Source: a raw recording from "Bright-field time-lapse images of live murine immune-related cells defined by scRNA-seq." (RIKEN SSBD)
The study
Single live mouse cells were filmed in bright field, then isolated by an automated cell picker and profiled by single-cell RNA sequencing, which gave each cell its type. One set covers three cell lines (T cell, leukemia, hematopoietic progenitor); the other covers primary blood CD4+ T, CD8+ T and B cells.

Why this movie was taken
It is one of many recordings made to pair a cell's live appearance with its sequencing-defined type; it was not chosen for any event. This cell was typed as T cell line; the three lines were apparently imaged as a mixture (inferred from the file name). Greyscale transmitted light, Nikon Ti2-E, 20x objective, one focal plane; no reporter, so brightness is optical contrast and depends on focus. 30 frames, 1 min apart, 0 to 29 min. The field is a 32 x 32 µm crop, enlarged 4x to 400 x 400 pixels (0.08 µm per pixel), so fine detail is interpolated. Contrast is fixed; no frames were dropped or averaged. The crop appears to be re-centred on the cell in each frame (inferred), so travel cannot be read. No treatment or control is recorded; medium, temperature and substrate are unknown.

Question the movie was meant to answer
What do the shape, outline, size and internal texture of this cell look like over 29 min, and do they change?

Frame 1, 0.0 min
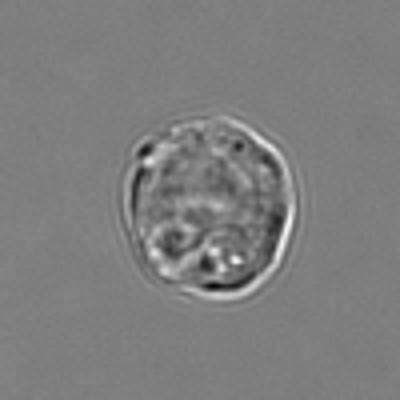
This is a single cell of a mouse T cell line, a proliferating lymphoid cell about 13-15 µm across, roughly twice the diameter typical of resting blood T cells. In lymphocytes generally, a large nucleus fills most of the volume and a thin rim of cytoplasm holds mitochondria, lysosomes and Golgi, often gathered near the centrosome on one side. Cortical actin and myosin under the membrane set the outline: even tension rounds the cell, while local weakening or actin assembly makes blebs, ruffles or a leading edge. The recording asks how stable that outline and interior are over 29 min without a known stimulus.

The cell is now intact and nearly round, with no extended lamellipod or trailing uropod, so it is not in a migrating shape. Its margin is gently faceted, and one shoulder carries a small dark-and-bright knob, perhaps a short bleb or a granule pressed against the cortex. The interior is uneven: a broad, finely mottled central region is probably nucleus, whereas compact refractile granules and rounded, vesicle-like bodies crowd one pole, probably lysosomes, vacuoles or lipid droplets. Without labels, and in one focal plane, neither the nuclear boundary nor organelle identity is certain, and one frame cannot show whether this asymmetry is lasting.

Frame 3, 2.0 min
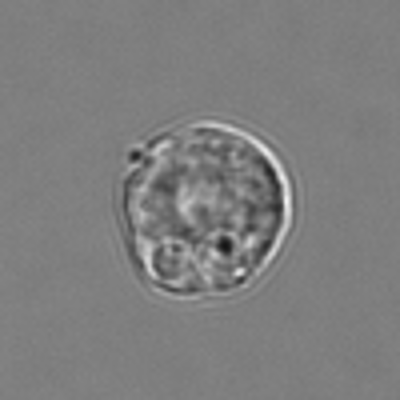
The cortex is reshaping within a minute while the cell keeps its overall size and polarity; its projected area changes by less than about 5%, though volume itself cannot be read from one plane. By 1 min the faceted shoulder opposite the knob has smoothed into an even arc, and the granule-rich pole flattens, then bulges again by 2 min. Probably actomyosin tension is shifting locally around the cortex. The diameter stays near 14 µm and no leading edge forms.

The knob now sits as a bead about 1 µm wide just outside the margin, which weakens the idea of an internal granule. It could be a small bleb, a membrane protrusion seen end-on, or an attached vesicle.

Granules and vesicles stay gathered at the same pole, so this asymmetry lasts at least 2 min, but they rearrange within it. A compact dark body with a pale surround is distinct from 1 min, and a rounded, vacuole-like body about 3 µm across has a clearer rim by 2 min. Motor-driven transport or cytoplasmic stirring could move them, but a slight roll or focus shift could also reveal them, so new formation cannot be claimed.

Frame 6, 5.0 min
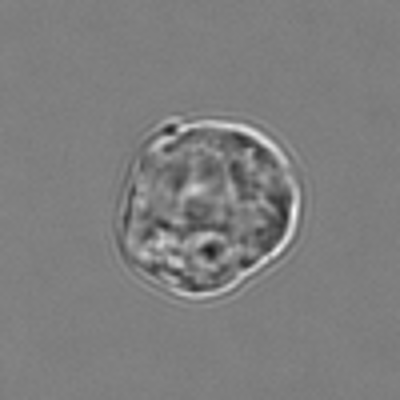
The T cell stretches and then dents without committing to migration. At 3 min the granule-rich pole pushes out obliquely while the flank beside it straightens, so the cell lengthens by about 1 µm, to roughly 15 by 13 µm. By 5 min it has shortened by a little under 1 µm, and that flank has dipped into a shallow concavity, leaving the pole as a broad, blunt bulge. Local actomyosin contraction with cytoplasm pushed toward the pole would explain this. One shallow dent is not a cleavage furrow.

The knob persists but lies flatter against the margin. It shifts about 3 µm along the cell edge, about half of that in the last minute. The dark body also ends about 25° farther round the cell in the same sense, but it makes its move between 2 and 3 min and then stays put while the knob keeps going. This mismatch argues against a simple rigid turn, and favours out-of-plane roll, or cortical flow carrying the knob. Lasting 5 min also makes a single ordinary bleb less likely, since these usually retract within a minute or two.

The vacuole-like body loses its rim by 3 min, perhaps by moving out of focus. The dark body fades at 4 min and returns as the edge contrast also dips and recovers, so focus is the likely reason, and the pole stays granular.

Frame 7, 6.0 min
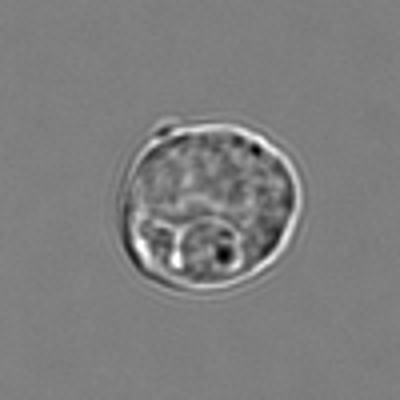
The T cell's cortex has relaxed back toward an even, round outline: the flank that was concave at 5 min is convex again and the pole no longer bulges. The cell is about 1 µm shorter along the axis through that pole, with nearly unchanged width. Recovery within a minute fits a transient local contraction rather than the start of division or migration.

Inside the granular pole, a thin-rimmed, rounded compartment about 5 µm across now stands out, beside a smaller one. It is probably a large vacuole or endolysosome, with the dark body inside it or overlapping it in projection. A pale arc already surrounded that body at 5 min, and sharper detail throughout suggests a focus change or roll, so sudden vacuole formation is unlikely, though swelling or fusion remains possible. A second curved line above it may be the nuclear envelope, indented by the compartment.

The knob moves only about 0.5 µm, so its earlier rapid shift has not continued. A dark granule appears under the opposite shoulder, perhaps newly in focus.

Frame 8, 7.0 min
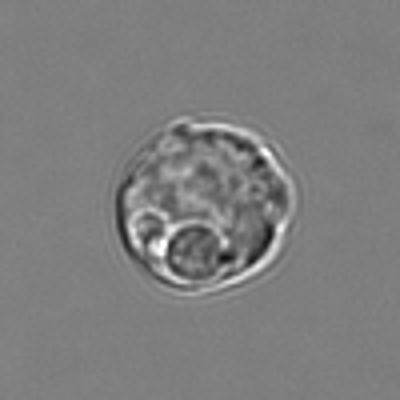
Most of the T cell's interior turns as a unit this minute. The knob, the dark granule under the opposite shoulder and the large compartment all shift about 10-13° around the cell centre in the same sense, and the bright refractile body between the two compartments moves somewhat more. Slight in-plane rolling of a loosely attached cell explains this most simply, perhaps with cortical flow.

The dark body does not follow. It drifts only about 0.4 µm the other way, so the compartment turns away from it and leaves it across or outside the large compartment's rim, smaller and fainter. So the earlier option that it sat inside is probably wrong: it more likely overlapped in projection. The large compartment, still 4.5-5 µm, and its 2.5-3 µm neighbour now have rounder, more complete rims, consistent with fluid-filled vacuoles; focus probably sharpened them, so growth is not shown. The presumed nuclear-envelope line is no longer distinct.

The cortex has also lost its even curve: the knob-side flank straightens and a low shoulder appears across the cell, without a leading edge.

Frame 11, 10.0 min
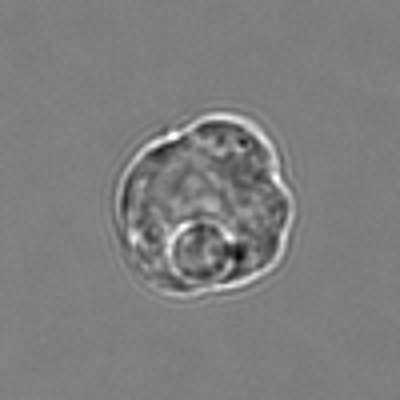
The T cell's cortex has broken its even curve more strongly than before, pushing out a broad lobe between two notches. The first dip forms beside the knob by 8 min, the neighbouring margin rises through 9 min, and at 10 min a second notch, toward the low shoulder, sets off a lobe about 8 µm wide. The lobe contains granules and grew over about 2 min, so it is probably cytoplasm squeezed outward by uneven actomyosin tension, not a clear, fast bleb. The notches are not opposite each other, which argues against cleavage.

The large compartment stays near 5 µm, with the dark body at its rim throughout: overlapping it at 8 min, then outside and bold again. They are probably tethered or closely packed. The smaller compartment flattens against its neighbour at 8 min, then loses its rim; defocus or roll is likelier than fusion, as the large one shows no clear growth.

The knob sits outside a continuous margin at 9 min, favouring an attached vesicle or protrusion, and is barely distinct at 10 min.

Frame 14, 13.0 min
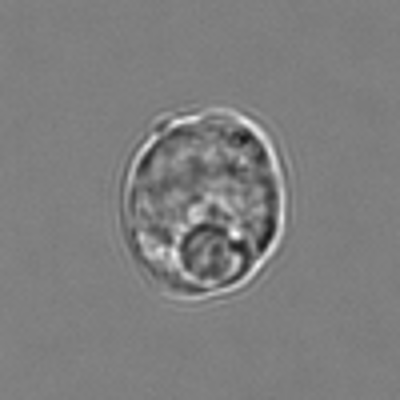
The T cell has reabsorbed its lobe and squeezed into a smooth oval. By 11 min both notches have largely filled; at 12 min the former lobe is only an angled shoulder, and at 13 min that flank is one continuous arc. The cell is now about 15 µm along the axis through the granular pole but only 12.5 µm across. Its waist has narrowed by about 1 µm since 10 min, mostly by 12 min, while the polar axis has gained a little under 1 µm. Cortical tension has probably spread around the waist, displacing cytoplasm lengthwise. This second recovery makes the deformations look like reversible contractility, with still no furrow or leading edge.

A low, pale crescent about 2 µm long lies outside the margin on the knob side at 13 min. It may be a shallow bleb or the knob seen flatter.

The large compartment stays near 5 µm, and the dark body remains at its rim while changing outline, supporting a lasting association. Curved texture within the compartment at 12-13 min could be enclosed material or overlying cytoplasm. A faint ringed body beside it at 11 min weakens the fusion idea, if it is the smaller compartment.

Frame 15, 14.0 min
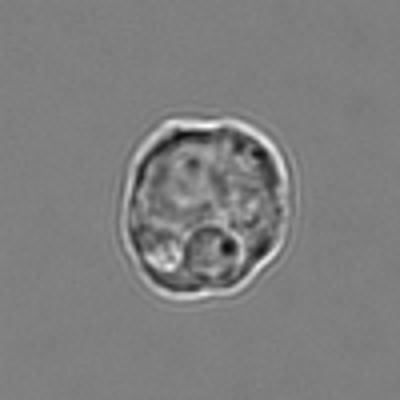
The T cell is relaxing from its oval squeeze. Its long axis drops from about 15 to 14 µm, while its waist widens from about 12.5 to 13 µm, as expected if tension around the waist eases and cytoplasm flows back. Relaxation is uneven: the end opposite the granular pole flattens into a shallow dip, and the flank beside the large compartment straightens with a slight dent. The pale crescent is no longer distinct, perhaps retracted or out of focus.

The dark body is now a compact bead about 1.2 µm wide, roughly 0.8 µm farther inward and inside the compartment's continuous pale rim. This reopens the possibility, judged unlikely at 7 min, that it is enclosed; lying above or below the compartment remains possible. The compartment itself stays near 5 µm.

A smoother rounded area with a small dark spot emerges in the presumed nuclear region, possibly chromatin with a nucleolus. Focus or roll probably revealed it, since the cell's edge contrast changed too.

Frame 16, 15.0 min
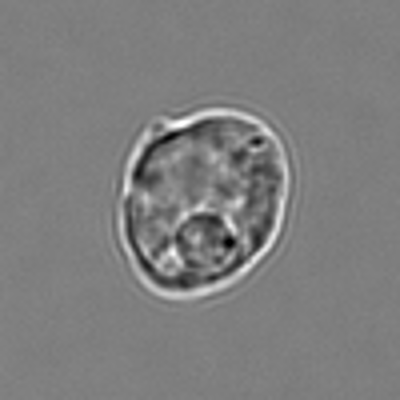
The T cell stops relaxing and elongates again, this time obliquely. The shallow dip opposite the granular pole becomes a broad, rounded bulge, and the dented flank beside the large compartment becomes convex. The long axis reaches roughly 15.5 µm while the width stays near 13 µm. Probably cortical tension fell at that end and cytoplasm pushed into it, so contractility is still fluctuating. The smooth, wide front has no thin lamellipod, so it does not show migration.

A bead about 1 µm wide now protrudes where the bulge meets the neighbouring flank. It may be the earlier knob back in focus or a new small bleb.

The large compartment, still near 5 µm, sits about 1 µm farther from the polar margin, as if carried with the cytoplasm. The dark body hardly follows and now interrupts its rim, so free suspension inside looks less likely than membrane attachment or overlap. The possible nucleolus is no longer distinct, which leaves that identification weak.

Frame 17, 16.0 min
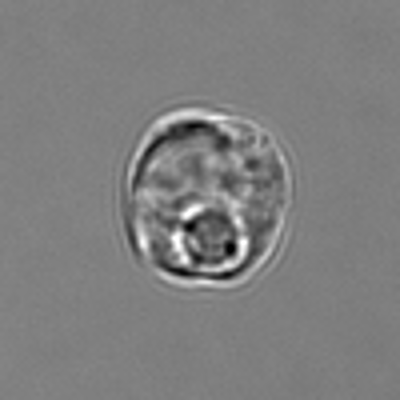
The T cell rounds up again, reversing the oblique stretch. Its long axis shortens to about 14.5 µm while the width stays near 13 µm, and the sloping flank that carried the bead is now convex. The granular pole flattens with a faint dent, bringing its margin closer to the large compartment, which itself hardly moves. Cortical tension has probably redistributed, pulling in the pole and letting cytoplasm fill the flank.

Beside that flank, the former bulge now has a thin, weak margin and small ringed granules, while the dark inner edge turns inward. It may be a thin cytoplasmic lobe or a tilted part of the cell. The bead is gone from view, so its identity stays open.

The large compartment shows a thicker pale rim and a second dark body about 3.5 µm from the first. Both lie just inside the rim, which favours membrane-attached or enclosed material, although overlap remains possible. Its darker interior looks slightly smaller, but changed edge contrast suggests focus or roll, so neither shrinkage nor new material is shown.

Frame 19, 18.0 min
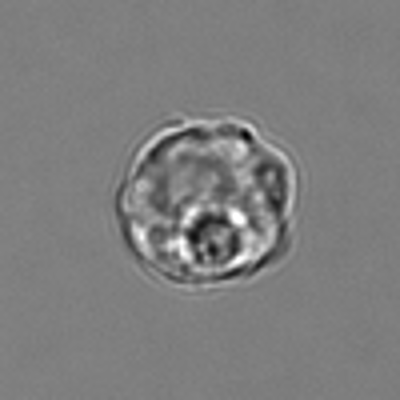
The T cell finishes rounding but then develops an uneven cortex. It broadens across the waist from about 13 to 14 µm and shortens along the polar axis by about 1 µm. The thin-edged, granular area bulges into a blunt lobe by 17 min, beside a shallow dip that becomes a sharper notch at 18 min. Granules and a dark-edged body inside the lobe support displaced cytoplasm over a clear bleb. Small steps and overlapping edges elsewhere may be shallow blebs or membrane folds, as if tension is now varying at several sites. A single notch still gives no evidence of cleavage.

The large compartment stays near 5 µm. The second dark body fades by 17 min, while the original stays bold inside the rim. At 18 min only a fainter spot lies about 1.2 µm away, farther inside. If it is the same body, free movement within a vacuole becomes more plausible than fixed attachment, but roll or focus could show a different granule.

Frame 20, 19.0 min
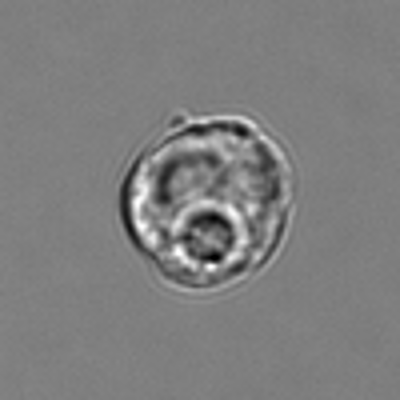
The T cell evens out its cortex again: the lobe sinks back and its notch fills within a minute, leaving a nearly round cell about 13.7 µm across. Cytoplasm has probably flowed out of the lobe as tension evened out there. The relaxation is local, because a shallow notch now sets off the granular pole as a low cap. A bead about 1 µm wide protrudes where a small edge step lay at 18 min, so that step may have been a bleb or attached vesicle, not a membrane fold.

The large compartment gains a rounder, nearly continuous pale rim, as expected for a membrane-bound vacuole under even pressure, and its mottled interior favours enclosed material. The dark spot is bolder and about 0.6 µm closer to the polar rim. It may move within the vacuole, but roll or focus could also explain this.

A C-shaped dark arc sharpens in the presumed nuclear region, perhaps a nuclear edge or peripheral chromatin. Focus probably revealed it, so chromatin condensation is not shown.

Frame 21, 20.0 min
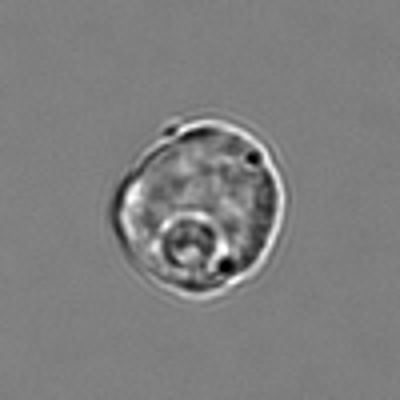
The T cell's cortex keeps trading one local deformation for another. The notch that set off the granular pole fills, so the low cap merges into a smooth arc, while the flank between that pole and the bead flattens and gains a small step at its shoulder. Tension has probably shifted along the margin; the cell stays about 14 µm across, without a leading edge or furrow. The bead persists at nearly the same margin position.

The large compartment moves about 1 µm sideways within the pole and stays near 5 µm. A bold dark body now lies clearly outside its rim. If this is the same body, free movement within a vacuole becomes unlikely and overlap in projection fits better. However, a dark smudge already lay near this site at 19 min, so another granule may have come into focus.

A second compact granule sharpens beneath the opposite shoulder, perhaps the one seen there earlier. The C-shaped arc has faded, and the edge contrast has changed, favouring focus or roll over nuclear change.

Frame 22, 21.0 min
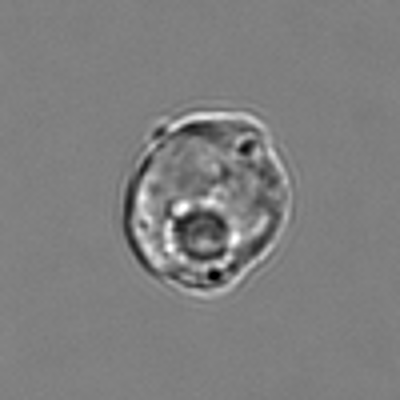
The T cell's cortex is deforming again, now on the side away from the flank that stepped inward at 20 min. That flank smooths out, while a notch forms beside the shoulder granule and the margin next to the granular pole flattens into a slight dip. Between them the margin bulges with a thinner edge and enclosed mottling, as in the earlier lobes, so cytoplasm is probably pushed outward between patches of higher tension. The cell lengthens to about 14.8 µm and narrows to 13 µm, with no leading edge.

The large compartment keeps its size, and its rim now breaks into bright beads, perhaps small vesicles or droplets packed around it. The dark body stays outside the rim but shifts roughly 40° around it, making enclosure less likely. Bead, shoulder granule and dark body all drift one way relative to the cell centre while the compartment drifts the other, which fits out-of-plane roll of structures at different depths better than in-plane rotation. Independent transport remains possible.

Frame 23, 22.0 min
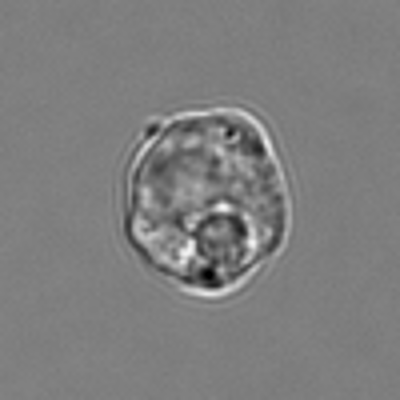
The T cell's cortex exchanges one set of dents for another while its size holds at about 15 by 13 µm. The notch beside the shoulder granule fills into a smooth flank. The dip near the granular pole shortens to a small step closer to the pole, and the opposite polar flank straightens, leaving a blunt, tapered pole. Probably tension eased on one side and rose on the other. No leading edge or furrow follows.

The large compartment shifts about 1.6 µm toward the relaxing side, still near 5 µm, leaving finely granular cytoplasm and a bright cluster beside it. Shoulder granule (about 1.7 µm), dark body (about 0.6 µm) and bead (slightly) drift the other way, as in the previous minute. This repeat supports continued out-of-plane roll, though cytoplasmic flow could contribute. The dark body now lies between the compartment and the polar cortex, again favouring a position outside it.

The rim fades on that side, and mottling strengthens in both the compartment and the presumed nuclear region; changed focus can explain this without rupture or chromatin change.

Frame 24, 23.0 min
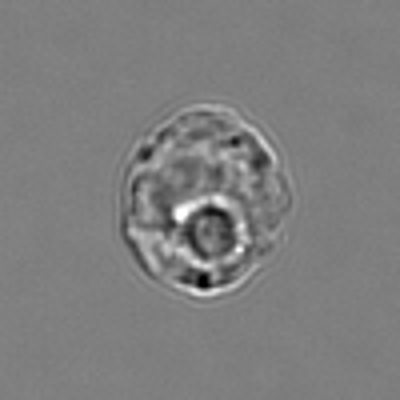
The T cell's cortex gives way again beside the shoulder granules: the flank that had just smoothed swells into a thin-edged, mottled lobe about 6 µm long, bounded by a notch at the shoulder and a break in the margin nearer the pole. Displaced cytoplasm under locally reduced tension remains the likeliest cause, especially as this flank bulged similarly at 21 min. The opposite end narrows into a low dome, but the cell stays about 15 by 13 µm, without a furrow or leading edge.

The large compartment moves about 1 µm back toward the bead side, reversing its last shift, so any roll is not continuing steadily in one direction. The bead moves about 2 µm and the shoulder granules about 1 µm, all toward the granular pole; tilt or cortical flow could do this, whereas in-plane rotation could not.

The compartment's pale rim is now thicker and nearly complete, arguing against rupture, while its darker interior looks smaller, probably through focus. The dark body lies clearly outside the rim, against the polar cortex, further weakening enclosure.

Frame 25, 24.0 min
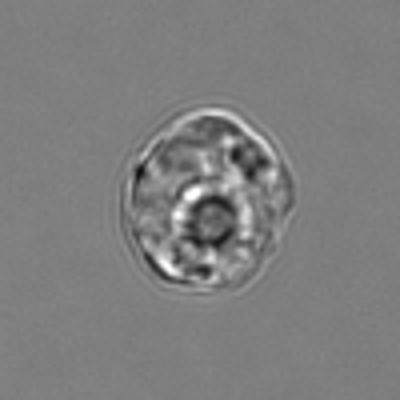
The T cell's cortex is partly evening out again. The shoulder notch fills, and the thin-edged lobe beside it persists as a lower, more angular bulge, with its far side sloping straight toward the granular pole. That pole broadens and flattens, shortening the cell from about 15 to 14.4 µm at nearly constant width. Tension has probably risen at the pole while the lobe drains only partly; there is no furrow or leading edge.

The large compartment moves about 0.9 µm away from the granular pole and is now centred less than 2 µm from the cell's centre, about half its distance at 6-14 min. So it has left the polar cortex, at least in projection, and polarity is weaker than before. The bead moves 1-1.5 µm the opposite way and lies flush with the margin, and the nearest shoulder granule follows by about 1 µm. This fits the cell tipping along its polar axis, although displaced cytoplasm or cortical flow could carry these bodies.

Three dark bodies now cluster at the shoulder, probably including granules newly in focus. The compartment's pale rim breaks into beads and fades toward the pole, while its interior stays intact, favouring changed focus over rupture. The dark body remains outside it, but fainter. A dark arc beyond the rim may again be an indented nuclear envelope.

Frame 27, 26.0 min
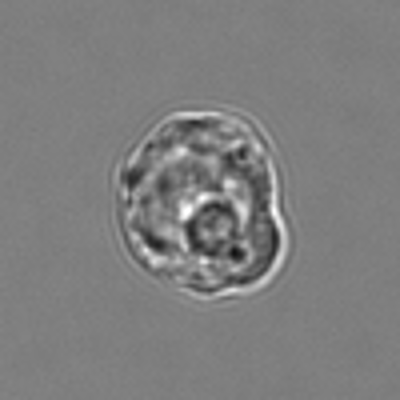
The T cell's cortex gives way at a new site, between the granular pole and the earlier angular lobe. This flank, straight at 24 min, rounds outward by 25 min. At 26 min it forms a smooth lobe about 7-8 µm across, with a notch on its shoulder side and a shallower one at the pole, while the old lobe sinks to a small step and then flattens. Cytoplasm was probably displaced from one weak patch to the next. The lobe is granule-poor, unlike earlier ones, so it may be a large bleb, although its slow growth is unusual for one.

The dark body shifts about 3 µm around the large compartment toward the lobe, while the compartment moves less than 0.5 µm and the knob-side bead turns only a few degrees. So cytoplasmic flow or transport probably adds to any roll. The three shoulder granules blend into one elongated dark mass at 25 min and are indistinct at 26 min, so their movement cannot be followed. At 25 min a clear gap separates the dark body from the compartment, further weakening enclosure and tight tethering; contact at 26 min may be overlap. There is still no furrow.

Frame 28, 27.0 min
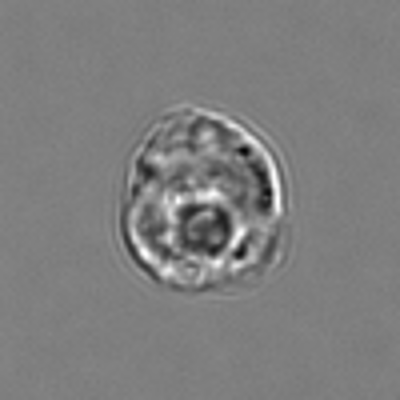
The T cell's cortex shifts its bulge back toward the shoulder. The flank between the shoulder granules and the polar lobe, nearly straight and dipping into a notch at 26 min, now swells outward by about 1 µm. Cytoplasm has probably moved into it as tension eased there. Dark granules line about 5 µm of its inner edge, carried in with the flow or newly in focus. The lobe keeps much of its outline behind a sharp step, but its margin is weak and its interior mottled, so it resembles the earlier thin cytoplasmic lobes and the large-bleb reading weakens. The opposite end narrows to a blunt apex; there is no furrow or leading edge.

A pale band again separates the dark body from the large compartment, so their contact at 26 min was probably overlap. Relative to the cell centre, each shifts about 0.6 µm, in opposite directions, so their centres end about 1 µm farther apart, further weakening tight tethering. A curved line inside the compartment may be enclosed membrane or overlying material; altered edge contrast suggests focus or tilt also changed.

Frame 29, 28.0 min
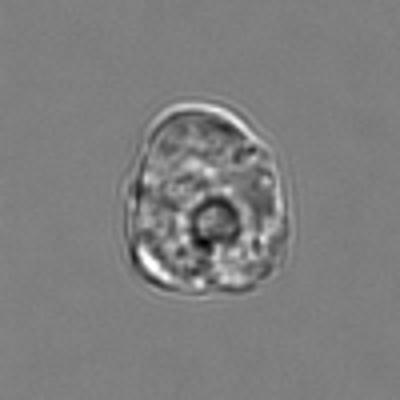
The T cell's cortex now gives way at the end opposite the granular pole. The blunt apex of 27 min swells into a broad dome, while the shoulder beside it dips and the other flank straightens. The long axis reaches about 15.3 µm at a nearly unchanged width of 12.5-13 µm, so cytoplasm was probably pushed lengthwise as tension eased at that end. The dome is smooth-edged and mottled, with no lamellipod. Its two borders face each other, but they are shallow, off-centre and about 9 µm apart, so they do not establish a cleavage furrow. The granular pole becomes broad and flat, with a faint dent in its margin.

The swollen shoulder flank keeps a thinner margin, and its step with the polar lobe largely smooths out. The dark granules lining it fade, so they may have moved or left focus.

The large compartment shifts about 1 µm obliquely away from the granular pole and again lies less than 2 µm from the cell's centre, as it did at 24 min. It now shows a dark ring around a paler interior, probably a focus effect, not emptying. A bold dark body touches its bead-side edge, while a fainter one lies near the earlier body's site; which is the original is uncertain, so the case against tethering weakens.

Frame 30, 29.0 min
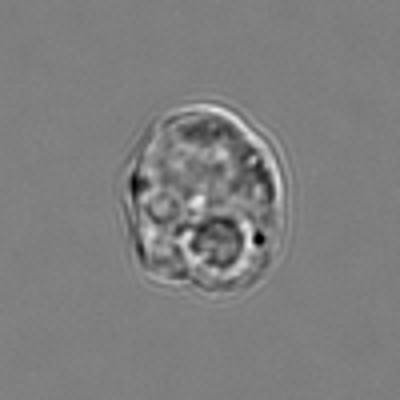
The T cell ends the recording still reshaping. The dip beside the shoulder granules fills into a smooth flank, while the opposite side of the dome slopes straight and the bead-side corner of the granular pole draws in. The faint polar dent of 28 min deepens into a shallow notch that sets off a rounded polar bulge around the large compartment, which has moved about 1.7 µm back toward that pole. Local tension has probably pushed cytoplasm and organelle together into the bulge, though tilt could contribute. The cell stays about 15 by 12.5 µm, without a furrow or leading edge.

A compact dark body sits beyond the compartment's pale rim, almost where the fainter one lay at 28 min. That fainter body was probably the original, so loose association again fits better than tight tethering. A separate ringed body about 2.5 µm across may be the earlier small compartment, further weakening fusion.

Over 29 min, the cortex repeatedly deforms and recovers while size changes little, as expected of fluctuating contractility in an intact, non-dividing cell. Polarity is less constant: the large compartment lay near the cell centre at 24-28 min and only now returns to the pole, at its original distance.

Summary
The cell, from a mouse T cell line, behaves like a pressurised body under an actomyosin cortex. Where tension probably eases, cytoplasm bulges out; where it rises, the margin dents. Without labels, this mechanism is inferred. The nearly round cell at 0 min stretches obliquely at 3 min, dents at 5 min and recovers by 6 min. It pushes out a granule-bearing lobe at 10 min, then squeezes into a smooth oval of about 15 by 12.5 µm at 13 min. It rounds up through 16-17 min, forms another notched lobe at 18 min and evens out at 19 min. From 21 min it is mostly oval, while lobes recur along the shoulder flank (21, 23 min) and nearer the granular pole (26 min). It ends at about 15 by 12.5 µm with a notched polar bulge.

A rounded compartment about 5 µm across, probably a vacuole or endolysosome, stands out at the granular pole from 6 min. Its size stays the same, but it shifts inward from 15 min, lies only about 2 µm from the cell centre at 24-28 min, and returns to the pole at 29 min. A dark body, if the same one throughout, shifts around it, most likely outside.

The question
The movie answers this partly. The outline clearly changes: the cell is nearly round at 0 and 19 min, lobed at 10, 18 and 26 min, and oval at 13, 23 and 29 min. Size changes little: the projected long axis stays about 13.5-15.5 µm, the width 12.5-14 µm and the projected area within about 8% of its mean, although volume was not measured. No furrow, lamellipod or uropod appears. Internal texture stays granular, with the large compartment persisting after 6 min, but polarity weakens while that compartment lies near the centre. Finer changes, including rim, mottling and fading granules, cannot be separated from focus or roll, and rolling of an uneven cell may also contribute to the outline changes. Travel and organelle identity are unreadable. Three other cells of this line also change outline from minute to minute, so the reshaping is not peculiar to this cell; none shows a comparable lasting compartment, so that is not a line signature.

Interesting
1. The cell forms and reabsorbs lobes within about 1-3 min, repeatedly on one flank. This could reflect a weaker patch of cortex and contractility without migration. Suspended fibroblasts show slow, irregular shape fluctuations over minutes, and blebbistatin blocks their contractions (PMC4275901). I am confident of the reshaping, less so of the cause here. Imaging F-actin and myosin, with and without blebbistatin or a ROCK inhibitor, would test it.

2. The 5 µm compartment is large for a lymphocyte organelle. It could be a swollen endolysosome, engulfed material or something overlying the cell. T cells do macropinocytose, but macropinosomes are usually 0.2-1 µm (PMC6954116), so a single macropinosome is less likely. Its persistence and constant size are fairly certain, its identity and origin are not; at 0 min it is not clearly resolved. Its move toward the centre and back could be transport, displaced cytoplasm or tilt. Confocal z-stacks with membrane, LAMP1 and LysoTracker labels, plus fluid-phase dextran uptake, would distinguish these.

3. The dark body changes position around the compartment, with a gap at 23, 25 and 29 min. It may be a loosely associated granule carried by transport or flow. Confidence is low, because identity and depth are uncertain. Fast 3D tracking with lysosome and lipid dyes, with and without nocodazole, would separate transport from roll.

